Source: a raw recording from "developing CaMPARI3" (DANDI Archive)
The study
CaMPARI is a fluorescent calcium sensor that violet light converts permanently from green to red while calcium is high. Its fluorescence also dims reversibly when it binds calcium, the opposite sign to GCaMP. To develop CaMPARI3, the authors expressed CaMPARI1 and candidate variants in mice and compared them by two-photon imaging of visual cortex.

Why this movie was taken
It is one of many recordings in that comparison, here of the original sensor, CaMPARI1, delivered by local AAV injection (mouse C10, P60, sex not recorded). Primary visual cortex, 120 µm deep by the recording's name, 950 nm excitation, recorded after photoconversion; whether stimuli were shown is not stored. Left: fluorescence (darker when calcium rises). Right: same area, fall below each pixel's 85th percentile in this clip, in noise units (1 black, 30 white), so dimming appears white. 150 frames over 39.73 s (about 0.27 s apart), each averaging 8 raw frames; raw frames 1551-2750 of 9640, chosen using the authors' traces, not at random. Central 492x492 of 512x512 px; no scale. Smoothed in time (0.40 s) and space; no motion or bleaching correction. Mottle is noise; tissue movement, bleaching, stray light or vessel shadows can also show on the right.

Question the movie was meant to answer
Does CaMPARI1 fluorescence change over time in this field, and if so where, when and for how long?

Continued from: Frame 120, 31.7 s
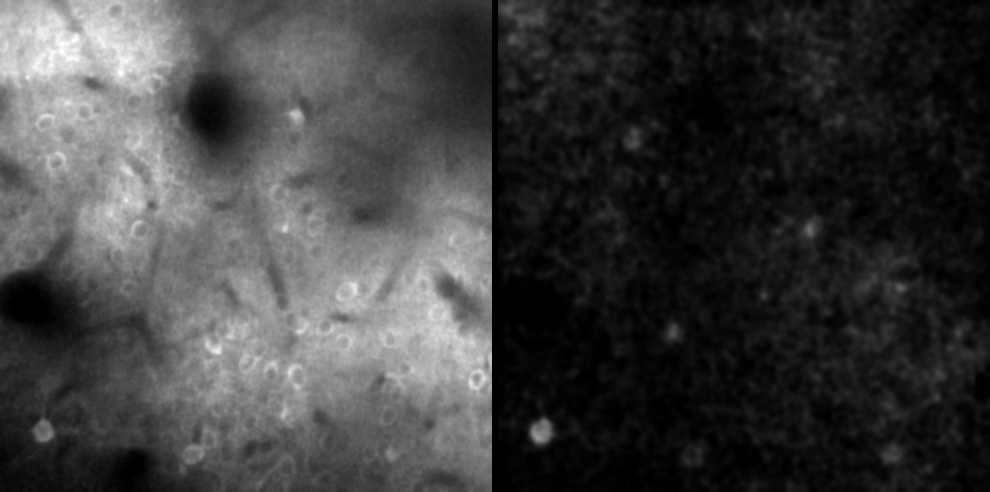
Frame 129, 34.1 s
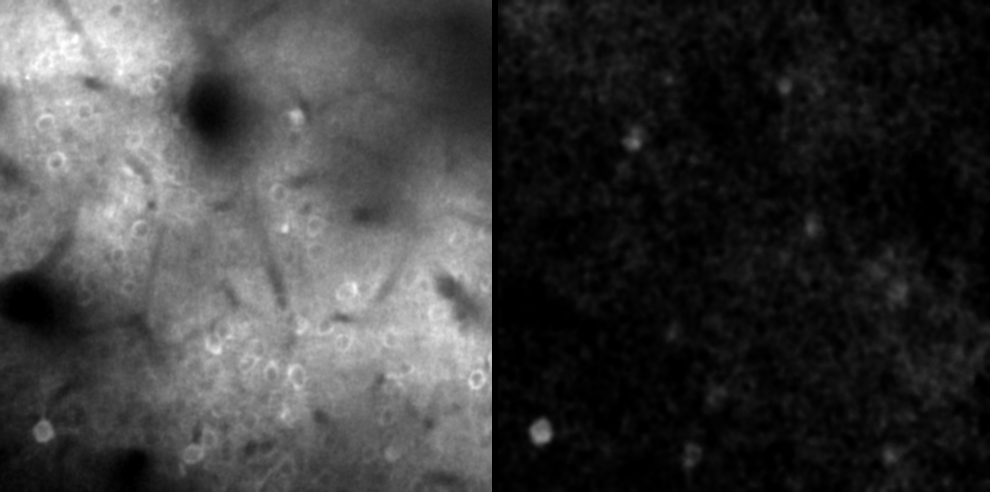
The corner neuron is probably sustaining its firing while the others drop out or switch roles. Its whole-soma dimming stays strong and nearly flat through 34.1 s, so calcium entry and clearance are probably close to balance. The compact source weakens from about 33 s and is faint by 34.1 s. The ring-shaped cell right of centre peaks near 32.0-32.5 s and eases steadily after it, so extrusion is probably overtaking entry in both.

The vessel-side cell edges up instead, and a compact source near the bright cell beyond the large vessel grows from about 33 s to reach 8% dimming by 34.1 s. No ring is visible there, so it could be a neuron slightly out of focus or a process beginning to load calcium.

Diffuse dimming eases only a little while the corner cell holds. Beside the capillary, the compact spot peaks again near 32.5 s, then weakens into a broad, faint patch. Neuropil or a defocused cell with raised calcium would fit; the absence of any paired brightening makes vessel movement less likely.

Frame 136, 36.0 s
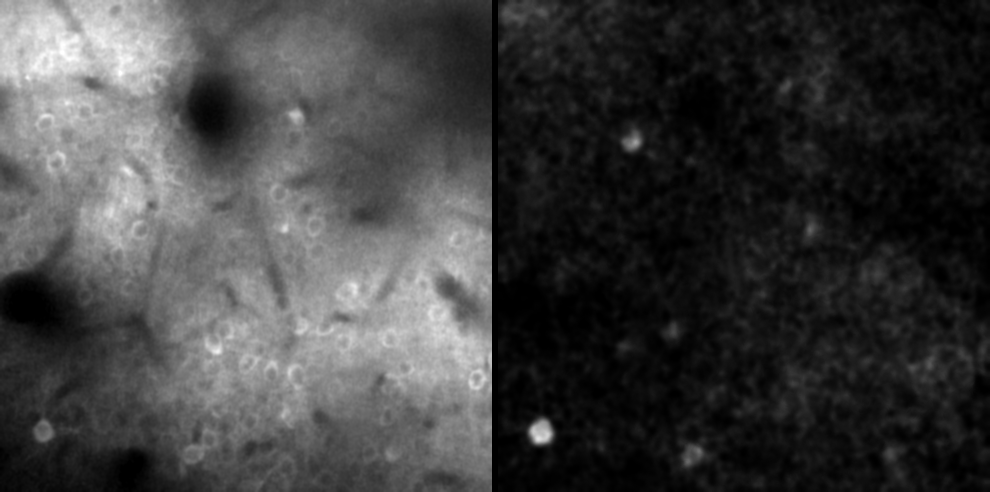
The corner neuron is probably firing harder again on top of an already sustained load. Its whole-soma dimming creeps up until about 35.2 s, then deepens faster to 36.0 s, so the near balance seen earlier has tipped back toward calcium entry. The sensor was therefore not fully saturated on that plateau.

The source beyond the large vessel behaves differently: it sharpens to a compact spot that peaks at about 10% near 35.2 s, then starts to recover, with roughly 60% of the response left at 36.0 s. It took some 2 s to build, so a short train of spikes fits better than one or two. Its small size leaves a process or a defocused cell possible.

The vessel-side cell eases, then strengthens from 35.5 s. The central lower-margin cell and the compact source also return, and the ring-shaped cell right of centre recovers weakly after a dip near 35 s. Diffuse dimming rises over the same second, supporting another shared input or a shared change in blood-related shading. Quiet cells keep their place and sharpness, so focal movement is unlikely to produce the weaker signals. The broad patch beside the capillary merges into this background.

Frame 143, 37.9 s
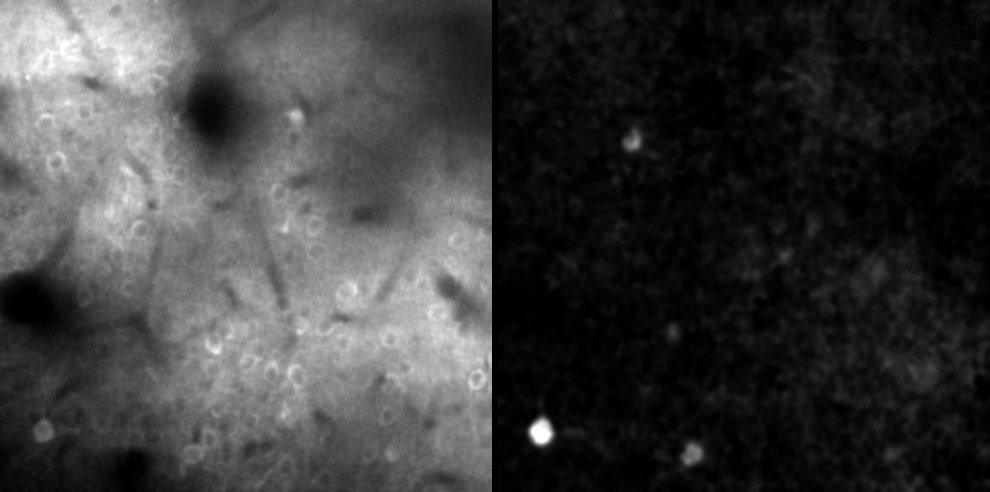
The corner neuron is probably still firing hard while the network activity around it subsides. Its dimming deepens until about 37 s, to nearly 30% of resting fluorescence, and stays strong through 37.9 s, so calcium entry is at least matching clearance. Its thin process dims by about 6% over the same seconds, more than in the earlier episodes, so calcium probably rises in a neurite as well as the soma.

Other cells recover. The compact source peaks near 36.5-36.8 s and then fades, the ring-shaped cell right of centre falls to a trace, and the vessel-side cell weakens from its strongest response of the clip. The central lower-margin cell eases only slightly. Diffuse dimming peaks at 6% near 36.5 s and recedes too, leaving two broad patches that could be neuropil or defocused cells. The corner neuron's persistence again argues against a shared brightness change as its cause.

A small new source appears by 37.3 s beside the long capillary near the centre, at a place that was quiet before. It dims by about 6% around a faint dark core, so it may be a weakly labelled neuron firing briefly; a change in the neighbouring vessel is the alternative. The earlier capillary spot further out does not return.

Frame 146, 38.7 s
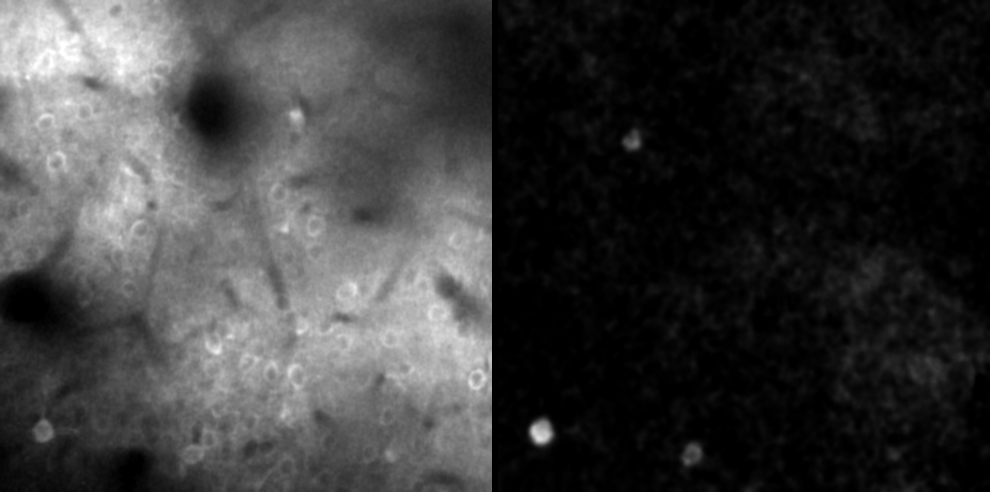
The corner neuron has probably slowed its firing at last, so calcium clearance is overtaking entry. Its dimming stays near the display limit until about 38.1 s, then eases through 38.7 s while remaining the strongest in the field. The faint streak along its thin process fades over the same period. This fits calcium falling in both soma and neurite, though the streak is too weak to compare their rates.

The other members of the group are recovering too. The compact source declines steadily and is nearly lost by 38.7 s, while the central lower-margin cell weakens to a thin ring and the vessel-side cell eases. This resembles the shared recoveries near 11 and 22 s, with the corner neuron again holding on longer than the compact source. Falling network drive would fit; quiet cells keep their sharpness, so returning focus is not needed.

Diffuse dimming clears around the central cells but lingers broadly on the side away from the corner neuron. That side has fallen about 2% further than the other over the clip, and the gap has widened slowly rather than with each episode. Slow regional bleaching or blood-volume change therefore fits better than a burst of regional neuropil activity.

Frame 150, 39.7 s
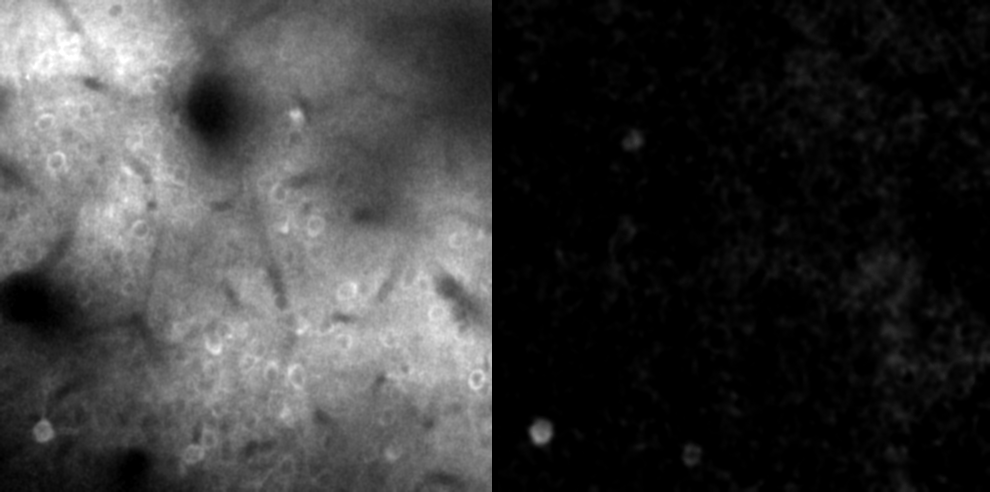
The active neurons are probably all clearing calcium now, so the third shared episode is ending. The corner neuron loses dimming steadily across its whole soma from 38.7 to 39.7 s, with no sign of renewed entry, yet it remains the strongest in the field. It has been active for about 11 s, and the clip ends before it reaches baseline. The central lower-margin cell fades to a faint ring, the vessel-side cell weakens alongside it, and the compact source is lost.

The lingering diffuse dimming shrinks to a patchy band on the side away from the corner neuron, where slow regional drift still fits. A ring-shaped cell below the vessel-side cell dims very faintly from about 39.2 s, too weakly to call firing.

Over the clip, CaMPARI1 therefore reports cell-specific dimming lasting seconds. One set of six somata, led by the corner neuron, dims in all three episodes, while two neighbouring central neurons each respond strongly only once. Weaker diffuse changes recur with the episodes; the field neither shifts nor blurs enough to produce them, so neuropil calcium or blood-related shading remain the candidates.

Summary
Upper visual cortex neurons carry CaMPARI1 in their cytoplasm. Spikes admit calcium, the sensor binds it and dims, and clearance restores fluorescence. Here a mostly quiet population shows sparse, cell-specific dimming lasting seconds. One ring-shaped neuron dims sharply at 4.3-5.1 s, by up to 30%, and recovers by about 11 s. Its direct neighbour dims at 13.9-14.7 s, peaks near 15.5 s and is nearly clear by 18.9 s. Each responds strongly only once. The isolated corner neuron dims three times: about 5-12 s, 16-26 s, and from 28.8 s to the end, when it is still recovering; its thin processes dim too. The compact source, the vessel-side cell, the cell right of centre and the two lower-margin cells join it in all three episodes, on staggered schedules. Diffuse dimming of about 5-6% recurs with the episodes and largely recovers in between. Firing bursts followed by calcium extrusion probably explain the strong somatic signals, while neuropil activity or blood-related shading could explain the diffuse component.

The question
Yes: fluorescence changes over time, and the movie shows clearly where, when and for how long, but answers only partly why. At 0.0 s nearly everything is at baseline. At 16.0 s one neuron is strongly dimmed and its ring has faded while neighbouring rings remain. At 21.6 s several separate somata are dimmed, and at 34.1 s and 39.7 s the corner neuron dominates. Strong responses last roughly 5-11 s; small spots last about 1-5 s. Locality and opposite trends between cells argue for calcium. The field does not shift measurably and quiet cells keep their sharpness, so movement or focus is an unlikely cause. The diffuse signal remains ambiguous, as do small spots against vessels or dark gaps: the lateral edge, the upper margin and the capillaries. The clip was chosen for its activity and has no stimulus record, so it shows neither typical rates nor visual responses.

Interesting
1. Shared episodes start near 5, 15-16 and 28 s, about 12 s apart, and recruit the same six somata each time; their time courses stay correlated after the diffuse signal is removed. This could reflect a recurring ensemble under slow, arousal-linked drive. Vasomotion, which runs near 0.1 Hz in pial arterioles of awake mouse visual cortex (PMC10676141), could shade the diffuse part, since blood-related changes alter even calcium-insensitive GFP under two-photon imaging (PMC12119086). Moderate confidence in the shared group, low in the rhythm, with only three cycles. Test: longer recordings with pupil, vessel diameter and a calcium-insensitive fluorophore.

2. The corner neuron responds repeatedly, slowly and for longest, with a second step up to nearly 30% near 37 s on top of a plateau. It could be an interneuron, a cell under stronger shared drive, or one whose heavy expression buffers calcium. Dimming across the whole outline does not set it apart, because the two strong central responders fill theirs too. The pattern is clear; the cause is uncertain. Test: interneuron markers and simultaneous cell-attached recording.

3. Two neighbouring neurons respond strongly about 10 s apart yet recover at nearly the same pace, each losing half its dimming within about 1.6-1.8 s of its peak. They probably receive different inputs, while sensor release or similar clearance could set the common pace. Good confidence in separate timing, low in what sets the decay. Test: repeated trials with spikes recorded from both cells.

